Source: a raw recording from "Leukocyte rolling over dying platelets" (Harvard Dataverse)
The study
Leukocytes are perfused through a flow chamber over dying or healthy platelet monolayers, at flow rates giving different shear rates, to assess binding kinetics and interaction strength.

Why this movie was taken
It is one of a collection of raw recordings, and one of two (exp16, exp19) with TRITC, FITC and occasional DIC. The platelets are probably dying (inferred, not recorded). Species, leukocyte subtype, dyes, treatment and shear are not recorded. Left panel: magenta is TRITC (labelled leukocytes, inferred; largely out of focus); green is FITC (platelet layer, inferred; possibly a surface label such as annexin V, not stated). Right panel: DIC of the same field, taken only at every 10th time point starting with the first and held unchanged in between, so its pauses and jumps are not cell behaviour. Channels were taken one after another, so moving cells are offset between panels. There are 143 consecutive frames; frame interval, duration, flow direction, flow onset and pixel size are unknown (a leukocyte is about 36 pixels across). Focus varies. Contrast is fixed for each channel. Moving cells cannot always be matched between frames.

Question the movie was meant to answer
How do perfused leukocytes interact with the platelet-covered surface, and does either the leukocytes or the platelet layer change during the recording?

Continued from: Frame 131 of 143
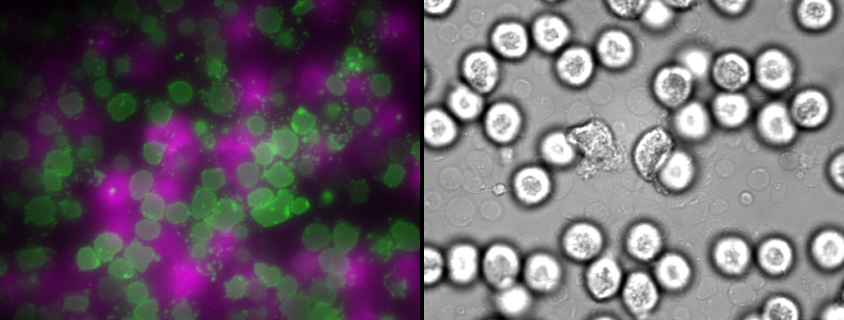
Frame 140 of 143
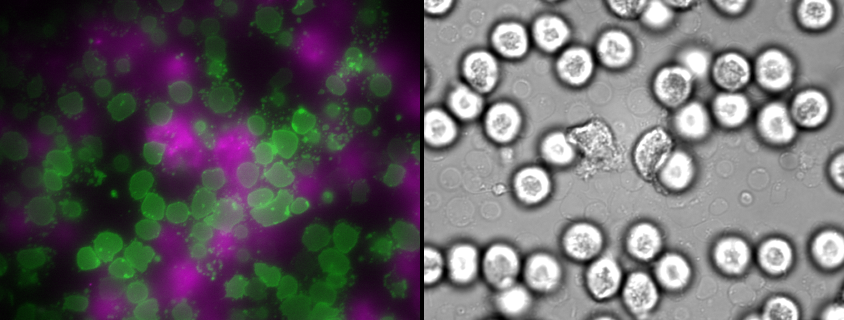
The slowing leukocyte has let go, so what I read as a move towards arrest was only a long pause. After the DIC view its TRITC signal lies about half a diameter farther on and dimmer, and by frame 133 the site is empty. A dimmer signal over a diameter farther along barely moves to the next frame and is gone by frame 135; this may be the same cell briefly rebinding, or another. The TRITC pattern changes unusually far just after each DIC exposure, so the frame gap there is probably longer and the release need not have been abrupt. Its bonds probably failed before integrins could secure it. The FITC-positive body beneath it stays behind, so release did not visibly strip material.

Beyond the elongated cell, two TRITC signals can tentatively be followed in the same general direction at about a third to half a diameter per frame, consistent with rolling. The small ragged, elongated and lower cells keep steady signals, as do round cells beside the lower one and near the earlier strand; DIC was not refreshed, so shapes cannot be compared.

The small round FITC body beyond the main cluster keeps its place as TRITC passes over it, so it is firmly attached. The edge fragment again alternates between elongated and compact forms without leaving, and the other platelets keep their outlines and puncta.

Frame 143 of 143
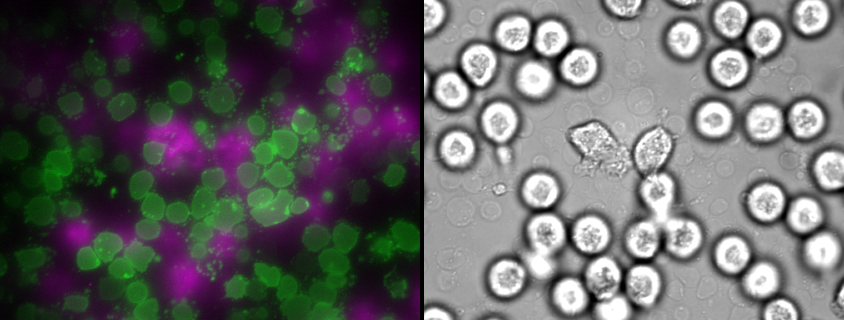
By the end of the recording, the surface firmly holds more leukocytes than at the start, while most still pass through. The DIC refresh at frame 141 shows the round cell gone from the small ragged cell's side, yet that cell keeps an angular body and a broad fringe reaching toward the elongated cell, so the fan seen at frame 121 was probably its own spreading rather than deformation by contact. The elongated cell, cleared of its flanking neighbour, is now pointed at both ends, with a fine process at one and a string of round cells at the other. The lower cell stays put among round neighbours, one of which has kept its site since about frame 91; another round cell, near the earlier strand, has held since about frame 81.

Brief holding also continues. One TRITC signal arrives at frame 142 and barely moves by 143; another near the field's edge advances only about a fifth of a diameter.

Most platelets and their puncta keep their places, including the small FITC body now under a leukocyte in DIC. The platelet the small ragged cell spread over has lost nearly all its FITC signal. Overall, passing leukocytes leave the layer intact, while a spreading one appears able to remove part of it.

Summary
Leukocytes flowing over immobilised platelets probably form short-lived bonds, classically P-selectin with PSGL-1, that let them roll or pause; integrins may secure a few more firmly. Here most leukocytes stayed round and moved in one general direction, typically about a quarter of a cell diameter per frame or less. Three irregular or intermittently irregular cells held from frame 1 to 143, with a fourth at the field's edge from about frame 5. Round cells arrested too: one from about frame 21 to 110, and others from about 81 and 91 to the end. Stationary leukocytes rose from four to about seven, and cells in view from 20–33 in the first three DIC views to 37–39 in the last three.

Comparing distant frames corrects my notes. The small ragged cell shifted about nine-tenths of a cell diameter toward its frayed side, so that side was its front. The platelet beneath that margin lost its FITC, from disc to crescent to spots to almost nothing (frames 61–124). A bright FITC body beneath the lower cell also faded (26–41).

Some passing cells moved in stop-and-go steps (103–111), and one slowed from frame 121 but left by 133. Strings of round cells formed and dispersed throughout.

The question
The movie answers this partly. Most leukocytes pass through or are held briefly (51, 103–111, 121–133), while others stay attached, with or without changing shape (1, 21–110, 91, 121, 141–143). Attached leukocytes do change, altering shape and, in one case, position. The platelet layer is largely stable: of 38 platelets compared, 37 kept at least nine-tenths of their FITC from about frame 40 to the end, and the general dimming of about 5% is probably bleaching. The losses were local, beneath held leukocytes; passing traffic caused none that could be seen. A few small FITC bodies were added (30, 53, 72). Binding strength, absolute rolling velocity and the receptors cannot be determined without time, shear, scale and label identities. With no healthy-platelet comparison, the movie cannot show whether dying platelets cause this behaviour.

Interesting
First, the small ragged leukocyte appears to crawl onto one platelet and remove it. Its advance ran across and slightly against the rolling direction, which suggests crawling rather than drag, and the FITC loss followed its margin. I am confident of the displacement and the loss, but only moderately sure of engulfment; tearing, or quenching of FITC in an acid compartment, could contribute. Activated platelets exposing phosphatidylserine are taken up by monocytes (PMC4084980). A pH-insensitive platelet label, confocal sections, and blocking actin or phosphatidylserine would test it.

Second, one bright signal slowed at the main platelet cluster's upstream edge, then sped away (103–111). Platelet edges might concentrate ligand or obstruct cells. Confidence is low, from one tentatively matched cell. Faster tracking of many cells, with P-selectin staining and blockade, would test this.

Third, small FITC-positive bodies arrived abruptly (53, 72), then changed shape repeatedly without leaving, suggesting platelet fragments caught from the flow on flexible attachments. I am confident they arrive and persist, but unsure what they are. Flow-stop imaging would separate passive bending from active movement; CD41 and annexin V staining could identify them.

